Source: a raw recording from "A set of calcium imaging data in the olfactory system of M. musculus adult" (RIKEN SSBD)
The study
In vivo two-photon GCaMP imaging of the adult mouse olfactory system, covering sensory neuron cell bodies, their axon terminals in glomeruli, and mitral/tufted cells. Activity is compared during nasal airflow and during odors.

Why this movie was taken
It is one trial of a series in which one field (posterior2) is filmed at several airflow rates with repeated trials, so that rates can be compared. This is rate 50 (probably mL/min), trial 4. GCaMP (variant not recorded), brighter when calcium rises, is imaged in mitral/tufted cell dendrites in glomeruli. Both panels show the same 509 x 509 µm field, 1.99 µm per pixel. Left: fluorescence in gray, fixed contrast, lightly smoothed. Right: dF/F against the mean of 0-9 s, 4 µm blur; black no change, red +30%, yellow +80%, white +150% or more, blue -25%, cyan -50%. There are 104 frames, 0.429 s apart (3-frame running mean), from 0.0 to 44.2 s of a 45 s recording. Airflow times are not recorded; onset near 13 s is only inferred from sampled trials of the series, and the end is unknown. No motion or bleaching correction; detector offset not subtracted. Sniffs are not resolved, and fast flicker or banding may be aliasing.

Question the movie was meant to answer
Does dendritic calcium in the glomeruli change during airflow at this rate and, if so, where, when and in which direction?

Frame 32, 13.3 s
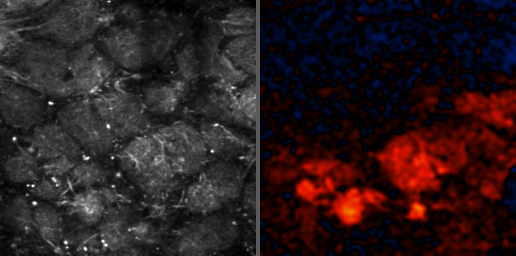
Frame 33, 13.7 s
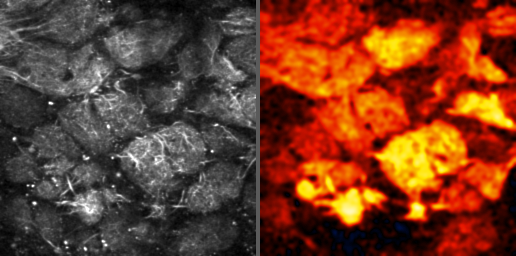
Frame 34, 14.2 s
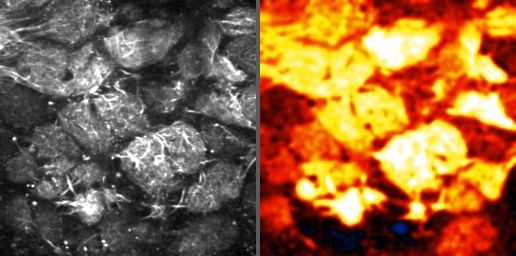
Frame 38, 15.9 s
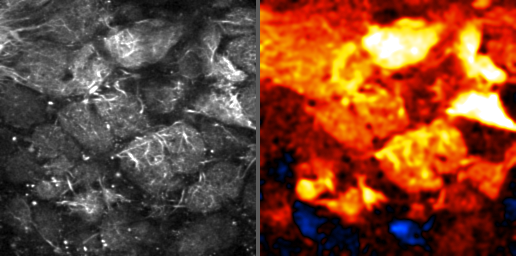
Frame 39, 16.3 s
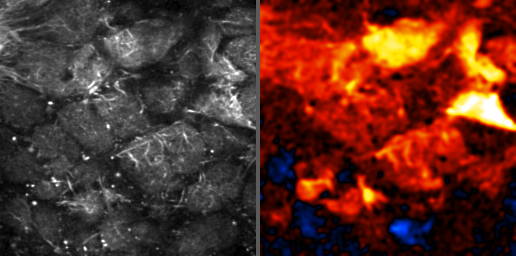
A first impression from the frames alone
Glomeruli weak or suppressed at onset form most of the late-active set. Seen: at 14-16 s the left-edge glomerulus, the compact right-of-centre one, the lower-left late tuft and the neuropil just below the elongated right-edge glomerulus are weak or below baseline. From about 23.6 s these same places rise, while the upper, central and large fibre-rich glomeruli stay flat or slightly low. At the right edge, a territory that stayed nearly dark beside a saturated neighbour becomes a main late responder. Inference: onset and offset may be carried by largely complementary glomeruli, through different receptor-neuron sensitivity or mutual inhibition. Strong onset responders could instead be adapted and unable to answer at offset.

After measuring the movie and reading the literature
Late-responding glomeruli are mostly weak at airflow onset
In one patch of mouse olfactory bulb, all 8 of the measured glomerular areas that brightened when nasal airflow seemed to stop had answered weakly when it started, but 6 other weak areas did not brighten, and the cause is untested.

The cause is untested: short air pulses, a breathing trace, receptor-terminal imaging and recorded stimulus times are all missing. What can be established is a spatial pattern in one field.

When air starts to move through the nose, most of this patch of olfactory bulb brightens within two seconds and, at the lowest rate, soon falls silent. Some ten seconds later a smaller set of glomeruli brightens. The reader proposed that these are mostly weak or suppressed at onset. 'Weak' is right: 8 of 14 weak regions but 0 of 10 strong ones rise above +0.1 late, and over six movies 47 of 81 weak against 5 of 63 strong region-trials. 'Suppressed' fits only 2 of 24 regions at the onset peak, one of which does not rise late here. Six weak regions stay silent, so the maps are not complementary. The compact right-of-centre glomerulus is not a late responder.

The negative relation holds in tiles and segments measured in separate trials (rho about -0.5, 0 of 300 shifted maps as low) and is absent before the stimulus. It survives absolute dF and position correction, though it thins to -0.15 in one trial without the lower-left quadrant. It repeats in 5 of 5 other movies of the same field.

Mechanism is less clear than the pattern. At rates 100 and 300 sustained activity in the elongated glomerulus collapses near 23.6-24 s, so airflow probably ends near 23 s. The lower-left tuft looks held down and released: it climbs from 18.0 s in all four rate-50 trials, crosses threshold at 22.3 s in the one rate-100 trial, and at 24.5 s in the one rate-300 trial. But only 2 of 8 late regions are lower during strong flow; two are clearly higher, and three have almost no late step at rate 300. A single inhibition-and-rebound rule therefore fails. Fixed differences between receptor types fit equally well or better, and one opened paper finds that suppressed M/T calcium usually mirrors reduced glutamate input. Adaptation of the strong responders may contribute but does not explain silent weak glomeruli.

The nearest work opened, PMC3578271, shows offset and rebound responses in juxtaglomerular neurons to odors; off-responses in mitral cells and increment- or decrement-selective M/T cells are also known. What remains is the onset-versus-late map for airflow without added odor. The probable source paper (Iwata et al. 2017, inferred) could not be opened, and the file name suggests it plots this series. I judge it a repeatable, one-field case of a known kind.

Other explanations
All mechanisms are inferred; percentages overlap because causes may combine.

1. Different receptor sensitivity without interaction between glomeruli (airflow-inhibited or off-sensitive receptor neurons). Fits the fixed map, and the different rate behaviour of different late regions, better than a single shared inhibition. M/T imaging cannot exclude it. About 40%.

2. Adaptation of strong onset responders (the reader's alternative). For: strong regions rise late in only 5 of 63 region-trials. Against as a full account: 6 of 14 weak, presumably unadapted, regions are also silent late in 50_4, and strong regions are back near baseline by about 18-19 s, some 5 s before the inferred end. Receptor adaptation could outlast that. Needs short pulses: not run. About 20%.

3. Return of breathing or a sniff burst; PMC3610170 warns of this. Against: it should recruit airflow-sensitive glomeruli, which stay flat; in three late regions the rise starts within 24.0-24.9 s across the four rate-50 trials. Breathing is unrecorded. About 10%.

4. Slow delayed onset response. Likely for part of the tuft at rate 50 and for the bottom-middle patch, already +0.16 at 19-22.5 s with an offset step of only +0.02 to +0.09 at rate 50. About 15% as a contributor.

5. Artefact (drift, bleaching, denominator, neuropil, regional gradient, averaging). Below 5% for the whole pattern; see tried_and_rejected.

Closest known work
Nearest: PMC3578271 (opened). Juxtaglomerular neurons in vivo show ON, OFF (tracking odor offset at three durations) and inhibited responses; 4 of 7 inhibited cells rebound. Same: offset and post-inhibition responses in the glomerular layer. Differs: odor, single interneurons, no onset-versus-late map over glomeruli.
What is left as new: the onset-versus-late relation across M/T glomeruli for airflow without added odor, in one field, with the source paper unread.
PMC4219419 (opened): mitral cells occasionally show off-responses; none in almost 1000 tufted cell-odor pairs. Differs: odor, cell bodies.
PMC6397952 (opened): M/T subsets respond to increments or decrements of odor concentration, likened to ON and OFF. Differs: odor steps, spikes.
PMC11908152 (opened): rising excitation goes with stronger suppression in subsets of M/T glomeruli. Differs: odor; passages read do not treat offset.
PMC8059884 (opened): suppressed M/T calcium nearly always accompanied by reduced glutamate input, which favours a presynaptic source over lateral inhibition; odor.
PMC6597857 (opened): 21 of 231 tufted and 2 of 89 mitral cells suppressed by clean-air inhalation. No offset map.
PMC13116878 (opened): cites airflow responses in about 50% of OSN glomeruli, varying by glomerulus.
PMC3610170 (opened): offset sniff bursts as a confound.
PMC4585128 (opened): habituation paper; my offset terms had no match.

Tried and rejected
Could processing have made it? The movie is a single optical plane, not a projection. A 3-frame running mean (about 1.3 s) and spatial blur can shift times by about half a second and bleed bright glomeruli into weak neighbours, but cannot make a map that appears about 10 s later, mostly elsewhere. My 24-28 s window mixes the offset step with the tuft's earlier climb, so 'late' does not mean 'offset'. dF/F could exaggerate dim regions, but dF gave the same sign in all six movies. Drift, bleaching and a pure position gradient do not account for it, although position explains part: rho falls from -0.57 to -0.40 in 50_4.
Tiles within a glomerulus are not independent, so shifted-map nulls were used. Hand regions were chosen after seeing the maps, and the region permutation p is only indicative; some regions (left, lower-left) may share a cause. Cut-offs matter moderately: strong tiles with a late rise in 50_4 are 11/132 at +0.07, 3/132 at +0.1, 2/132 at +0.15.
Rejected: the compact right-of-centre glomerulus as a late responder; full complementarity; one rate-gated release rule for all late regions (2 of 8). One early superpixel attempt failed on a software argument.
Not testable: short pulses, breathing, receptor terminals, pharmacology, other animals.

